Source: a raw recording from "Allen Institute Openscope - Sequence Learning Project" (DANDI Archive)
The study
Head-fixed mice passively watched three 2 s greyscale natural movie clips (A, B, C) while four visual cortical areas were imaged at two depths each. Random-order sessions came before and after training on the fixed sequence A-B-C. The study asks whether cortical neurons come to predict a learned sequence, and whether this is common to several areas.

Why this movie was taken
It is one recording of many, a random-order session with three earlier training sessions on record, excerpted about 6 min in and not chosen for its content. Awake male mouse 686381 (137 days, Cux2-CreERT2;Camk2a-tTA;Ai93); two-photon imaging of anteromedial visual cortex (AM), 283 µm deep. GCaMP6f in upper-layer excitatory neurons brightens when a cell fires. Left: fluorescence. Right: same field as dF/F against each pixel's median in the clip, 0% black to +39% white; flickering speckle is noise. 142 frames over 59.32 s, about 0.42 s apart, each averaging 4 raw frames; 1.21 µm per pixel; smoothed, motion-corrected by the authors. Onsets (s): A -1.2, 6.8, 32.9, 40.9, 44.9, 46.9, 50.9; B 0.8, 12.9, 14.9, 16.9, 20.9, 22.9, 26.9, 34.9, 52.9, 54.9, 58.9; C 2.8, 18.9, 24.9, 28.9, 30.9, 42.9, 48.9; grey 4.8, 8.8, 10.8, 36.9, 38.9, 56.9. Running speed 0 cm/s throughout.

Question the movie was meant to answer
Which cells, if any, change in brightness, when, and does this relate to the clips or grey screen?

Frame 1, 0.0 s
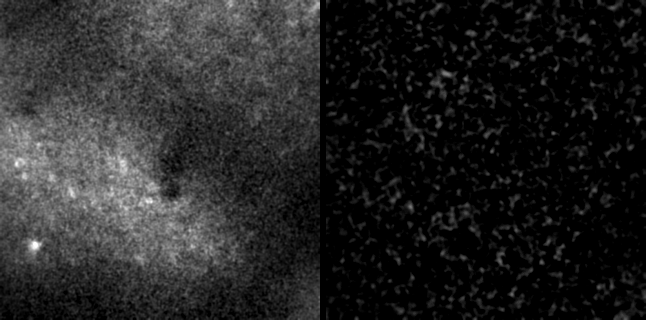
The tissue is anteromedial visual cortex of an awake, stationary mouse, at a depth where Cux2-lineage excitatory neurons of the upper layers mingle with dendrites and axons. When such a neuron fires, voltage-gated channels admit calcium, GCaMP6f binds it, and the cell brightens within a fraction of a second, then fades over roughly a second as calcium is pumped out. AM is a higher area that receives input from primary visual cortex and other cortical and thalamic sources, so its cells may follow a clip's content, its onset, or internal state. This session presents clips in random order after training on A-B-C, so it can ask whether responses depend on the clip alone or also on what preceded it.

Clip A has been running for 1.2 s, and the population looks quiet. Baseline fluorescence comes mostly from diffuse neuropil, strongest in one oblique band where a few small bright profiles, probably somata or processes, stand out. One compact spot is much brighter, but it shows no matching dF/F rise, so its brightness is resting signal rather than a burst of firing. The dark gap beside the band is probably a blood vessel or its shadow. The dF/F speckle forms no convincing cell-shaped event, though sparse or weak firing could be hidden in it.

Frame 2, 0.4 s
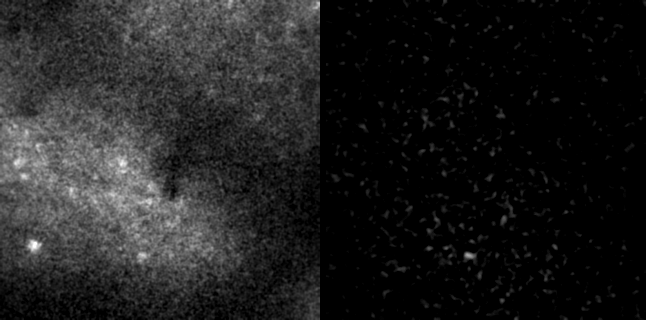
A single cell, or a thick process of one, has probably just fired. At the lower edge of the bright neuropil band, a compact profile roughly the size of a small soma brightens in both the fluorescence and the dF/F, where nothing stood out 0.4 s earlier. Agreement between the two views favours a real calcium rise over speckle, but one sample cannot settle it. A rise within one interval fits GCaMP6f reporting a brief burst, and persistence or decay over the next second would strengthen that reading.

Clip A is now about 1.6 s old, so this is not a prompt onset response. The cell may be driven by a late feature of the clip, or be firing spontaneously; only repeats of A can separate these.

Its neighbours stay quiet, and the steadily bright spot still shows no dF/F rise. The sparser dF/F speckle is probably not a fall in neuropil calcium: the signal drops by about the same absolute amount over dim tissue as over the band, whereas a loss of GCaMP6f signal should be largest where neuropil is dense.

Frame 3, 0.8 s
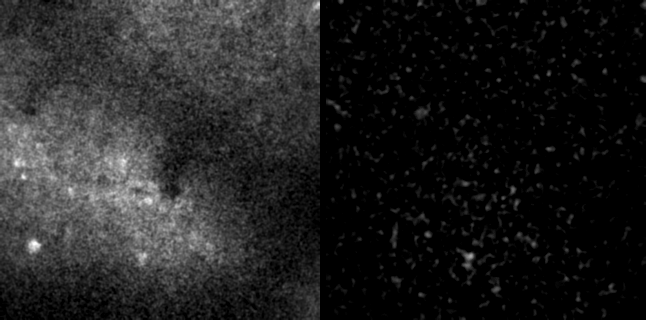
The cell at the lower edge of the neuropil band still holds raised calcium, which strengthens the case that it fired. Its dF/F signal stays in the same place for a second sample, with a somewhat dimmer peak, and the matching profile is still visible in the fluorescence. Persistence with a modest decline fits GCaMP6f losing calcium after a brief burst, whereas speckle would not usually return to the same spot. The signal now has a fainter second lobe beside it, perhaps a proximal dendrite or simply noise.

Clip B is only now beginning. The rise preceded it, so B cannot have caused it; late clip A content or spontaneous firing remain possible.

A faint, soma-sized patch has appeared far from this cell, in dimmer tissue, but it barely exceeds the speckle and needs another sample. The background has risen slightly, again by a similar amount in dim and bright tissue, so it still says little about the neuropil.

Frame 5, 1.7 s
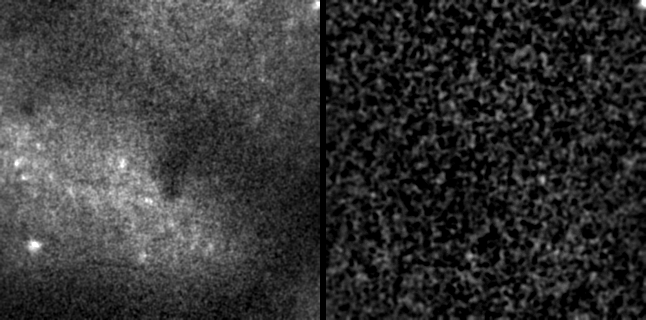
The cell at the lower edge of the neuropil band is returning to baseline. Its dF/F focus persisted at 1.3 s and is now nearly lost in the speckle, so the transient lasted about a second, as expected when GCaMP6f follows calcium being cleared after a brief burst. The cell did not fire visibly again during clip B's first 0.9 s.

The dF/F floor rose across the whole field by 1.3 s, about half a second after B began, and has stayed up. Neuropil input is an unlikely cause, because dim tissue and the dense neuropil band gain nearly the same absolute signal. A uniform added light, such as screen light reaching the detector during a brighter part of the clip, fits better. The tissue does not move, and a focus change would alter structures unevenly.

The distant soma-sized patch did not persist, so it was probably noise. A smaller spot beyond the vessel shadow has lasted two samples without a clear fluorescent profile. A profile cut off at the field's corner has just brightened strongly; with the tissue stationary, firing is the likelier cause.

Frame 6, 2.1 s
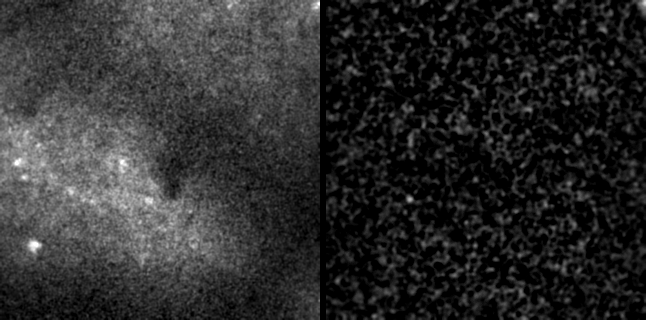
One small profile inside the bright neuropil band may have just fired, 1.3 s into clip B. A compact dF/F focus appears there, among the row of small bright profiles in the fluorescence, and nothing stood out at that place 0.4 s earlier. It is small for a soma, so a dendrite, a bouton cluster or the edge of a cell is possible. With a single sample, noise is not excluded; a fading trace in the next frame or two would favour calcium.

The cell at the lower edge of the band now shows no dF/F above the speckle, so its transient has ended. The spot beyond the vessel shadow has also gone, and without a fluorescent profile it was probably noise. The corner profile has dimmed but not vanished, as a decaying calcium signal would.

The field-wide dF/F floor has fallen again while B continues, by a similar amount over dim tissue and band. Neuropil calcium should change most where neuropil is dense, so this favours stray light that follows the clip's changing brightness; other showings of B can test that.

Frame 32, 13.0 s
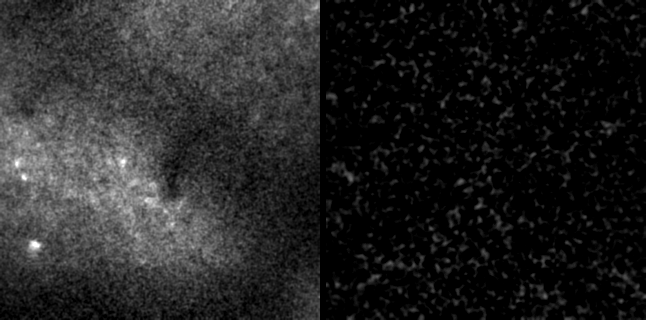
Several separate neurons or processes have fired sparsely, mostly during grey screen, and a small profile directly beside the steadily bright spot gave the strongest transient. Its calcium climbed from 10.5 s, peaked at 11.4 s, was still raised at 11.8 s and nearly gone by 12.2 s. Growth over about 0.9 s, then loss within another, fits GCaMP6f following several spikes rather than one. The bright spot held its place while this neighbour appeared, which argues against sideways tissue motion. Grey had been on since 8.8 s, so the firing is probably spontaneous, though a delayed effect of clip A is not excluded.

Earlier, the corner profile flared again at 4.6 s. One small band profile fired at 6.7 s, at the end of a grey screen, and again at 9.3 s, early in the next, fading over about a second each time. A soma-sized profile above the band rose late in clip A, at 8.4 s, and had gone one sample later.

At 12.6 s, another of the small band profiles flared in both views, before clip B began at 12.9 s. Its dF/F was almost gone by 13.0 s, unusually fast for a somatic transient; a bouton or a dendrite is possible.

The tissue is now quiet, but B is only 0.1 s old, too early to judge a response.

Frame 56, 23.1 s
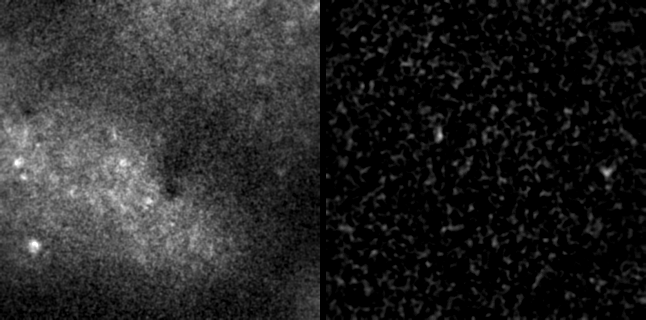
Several separate neurons or processes have fired, and the strongest were a pair of adjacent profiles in the dim tissue far above the neuropil band. They brightened together late in one clip B, at 14.7 s, peaked at 15.1 s just after B restarted, and faded over about a second. They may be two neighbouring cells sharing input, or one cell and its process. The steadily bright spot also rose for one sample at 13.5 s, 0.6 s into B, its first detectable activity.

A second cluster came late in another B (onset 20.9 s). A soma-like profile at the outer end of the band rose at 21.9 s, stayed up through 22.7 s and is now returning to baseline. At 22.3 s a compact profile far beyond the vessel shadow flared in both views, then faded. Near it, another focus was faint at 22.7 s and is stronger now, so it began before B restarted at 22.9 s. A small streak in the band has just appeared, in one sample only.

None of these cells repeats at the same phase of the other B showings, so they give no evidence of tuning to B. The field-wide dF/F rise does repeat: it has appeared about 0.4–1.1 s after each of the five earlier B onsets, nearly equal in dim tissue and dense neuropil. That is the behaviour of screen light leaking into the detector, not of calcium in the neuropil.

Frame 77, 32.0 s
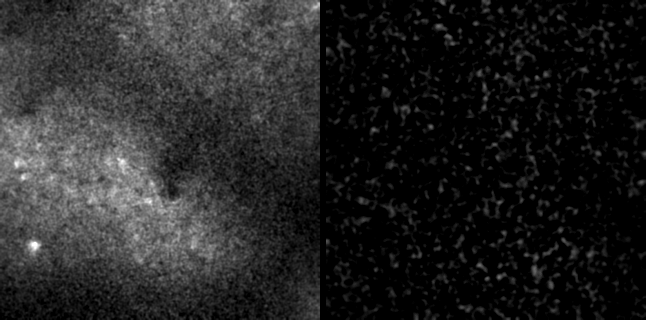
A run of separate neurons or processes fired in turn, and the tissue is now quiet again. During one clip C (onset 24.9 s) the cell at the band's lower margin, last seen active at 0.4 s, brightened at 26.1 s. It dipped, then climbed to a larger rise that lasted until 27.8 s, into clip B, so it probably fired more than once. At 26.9 s, just as B began, the compact profile far beyond the vessel shadow flared again; it had fired at 22.3 s, at a different phase of B.

At least four profiles then fired in the next C (onset 28.9 s). One of the pair far above the band rose at 29.4 s and was still raised at 30.3 s; a profile cut off at the field edge was bright at 29.9 s and nearly gone by 30.3 s. The lower-margin cell fired once more at 30.3–30.7 s, while a soma-sized profile above the band grew from faint to strong. All had faded by 31.1 s, as expected if GCaMP6f followed short bursts.

C restarted at 30.9 s. A small band profile rose at 31.1 s, persisted at 31.6 s and has now faded; the same profile had fired in grey. At matched phase, neither early profile has fired again, and the far one had already fired in B, which argues against a reliable response to C. The field-wide background again rose early in each clip and fell late, consistent with screen light.

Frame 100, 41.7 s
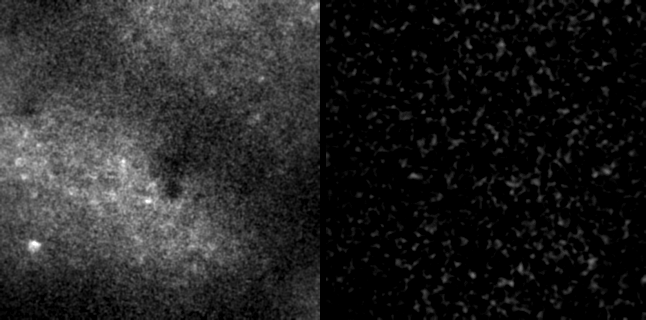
The interval's strongest firing came late in clip A (onset 32.9 s). A profile in the band's lower tissue peaked at 33.2 s and was nearly gone by 33.7 s. The lower-margin cell then climbed from 34.1 s to a large peak at 34.9 s, about 57% above its baseline, and decayed over about 1.5 s into clip B. At 34.9 s several other separate profiles were active with it, one of them above the band and another below the vessel shadow. Such brief co-activity could reflect shared visual or internal drive; one occurrence cannot say which.

At least three neurons or processes also fired during prolonged grey screen (from 36.9 s), so clip content is not required. Recurrent cortical input or fluctuating arousal is a likelier driver there. A small profile beyond the vessel shadow was bright at 39.1 and 39.5 s and gone by 40.0 s, and another far above it peaked at 39.5 s and had faded by 40.4 s. A third, at the upper field edge and one of the pair active earlier, rose at 40.0 s and held at 40.4 s. The far profile brightened again at 40.8 s, just before clip A, probably a second burst.

No cell clearly responds in A's first 0.8 s. The dF/F floor was steady in grey and is now falling during A, as it did in earlier showings of A, which supports screen light as its source.

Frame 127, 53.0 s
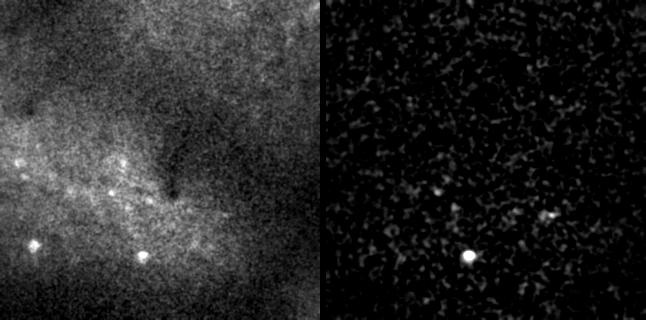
The lower-margin cell has just fired strongly as clip A gives way to B. It was at baseline at 52.6 s and is intense at 53.0 s in both views, about 54% up, as a burst of spikes reported by GCaMP6f would be. Two small band profiles and one beyond the vessel shadow also rose, more weakly. B is only 0.1 s old, so late-A or spontaneous firing is likelier than a response to B, although frame averaging blurs this timing. The tissue stays in register, so firing explains the rise better than movement.

Earlier, at 42.1 s and 1.2 s into A, three widely separated profiles flared in one sample, at two field edges and beyond the vessel shadow; only the last stayed active for another second. The lower-margin cell fired more weakly at 44.2–45.4 s, late in C and into A. A profile far above the band was bright at 48.8 s, late in A. It had also brightened at 33.7 and 46.7 s, always in A, but at two phases and in only three of the seven showings.

At 52.2 s, 1.3 s into A, dF/F rose at the steadily bright spot and along a faint strand toward the band, then vanished by 52.6 s. The strand meets the spot, so it is probably a dendrite briefly filled with calcium as the cell fired. A soma-sized patch above the band was active at 50.5–50.9 s, starting before A, and had gone by 51.3 s.

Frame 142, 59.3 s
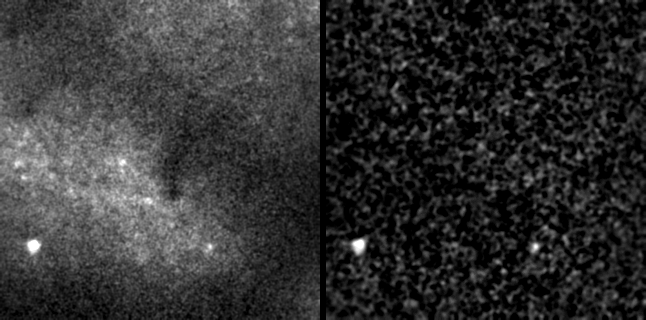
The steadily bright cell has fired an intense burst that sent calcium through its dendrites, the largest event of the movie. It first rose modestly at 53.9 s, sank by 54.7 s and rose again at 55.1 s, 0.2 s into clip B. At 55.5 and 56.0 s the soma was at the display limit and several dendrites, one of them more than 100 µm long, lit up and branched into the band. This shows that the bright spot is a neuronal soma, and the longest branch follows the strand seen at 52.2 s. Soma and dendrites brightened within one sample, as expected if spikes travelled back from the soma and opened dendritic calcium channels, though dendritic spikes could add to this. The dendrites had faded by 56.8 s, while the soma's surround declined with a half-time of about 1.1 s and remained raised at 59.3 s. Thinner processes clear calcium faster because they have more membrane per volume. The rise began before grey (56.9 s), so grey did not trigger it.

The lower-margin cell's 53.0 s transient held at 53.4 s and faded by 54.7 s, as firing would. It fired again in grey, growing from 57.2 to 57.6 s and almost gone by 58.1 s. A distant profile was bright only at 57.2 s.

At the band's end nearest the vessel side, a profile emerges at 58.9 s, as B starts, and strengthens by 59.3 s, too early to credit to B. The field-wide rises at 53.4, 55.5 and 59.3 s each follow B's onset and match the screen light.

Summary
Upper-layer excitatory neurons in AM fire sparsely and intermittently in this minute, over a diffuse neuropil signal that shows no clip-locked change once stray light is allowed for. Spikes admit calcium, GCaMP6f binds it, and single cells or processes brighten, typically for about a second. About two dozen profiles do so, most only once or twice. The lower-margin cell is the most persistent, with rises starting near 0.4, 26.1, 30.3, 34.1, 44.2, 53.0 and 57.2 s. Other clear events are a neighbour of the bright cell in grey (11.4 s), an adjacent pair far above the band (15.1 s), and several profiles active together at 34.9 s.

The bright cell produced the largest event. After brief rises at 13.5, 52.2 and 53.9 s, it rose again at 55.1 s. By 55.5 s calcium filled its soma and a branching set of dendrites, one more than 100 µm long. The dendrites faded within about a second, while the somatic signal decayed with a half-time near 1.1 s and was still raised at 59.3 s. One intense burst could explain this, since spikes travelling back into dendrites open calcium channels there; later spikes may have prolonged it.

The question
Many cells change brightness, but none shows a reliable relation to the clips or grey. Events in grey (11.4, 39.1–40.8 and 57.2–57.6 s) show that a clip is not required. The bright cell's large rise began just after B restarted at 54.9 s. Yet of the nine earlier B showings two had weak rises and seven had none, and it also rose in A, so B alone is not sufficient. Five of the lower-margin cell's seven rises began 1.2–1.6 s into A or C, but most showings of A and C had none, and a pattern this good arises often by chance. One profile far above the band brightened only in A, in three of seven showings, which is also unconvincing among so many profiles. Weak or occasional tuning remains possible, because repeats are few. In GCaMP6 mice, most events of one or two spikes go undetected under typical imaging conditions (PMC8060029).

What does follow the clips is the whole-field background. It rises 0.4–1.1 s after all 11 B onsets, falls through A, rises then falls in C, and stays nearly level in grey. The change has almost the same absolute size in dim tissue and in dense neuropil, so it is very probably screen light reaching the detector. In two other recordings of this mouse, one of AM on another day and one of PM, the background follows the same clip-specific course; recordings of two other mice do not show it.

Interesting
1. The bright cell's burst filled its dendrites, whereas its earlier rises stayed mostly at the soma, with a faint strand at 52.2 s. The burst may have been stronger, or dendritic spikes may have joined in. I am confident of the spread and unsure of the cause; display saturation hides the somatic peak. Unclipped traces, faster imaging of soma and dendrite, and targeted electrophysiology would help.

2. Several separate profiles were active together at 34.9 s and three at 42.1 s, both late in clip A, while most other activity was staggered. Shared visual input, internal state or chance are all possible. Session-long traces over many repeats of A, with pupil size, could separate them.

3. The stray light matters to the study, because it has a different time course in each clip. Uncorrected, it could make unresponsive cells seem tuned to B, or make A and B seem distinguishable. Subtracting the surrounding background should remove most of it, and recording with the laser off while the clips play would measure it directly.

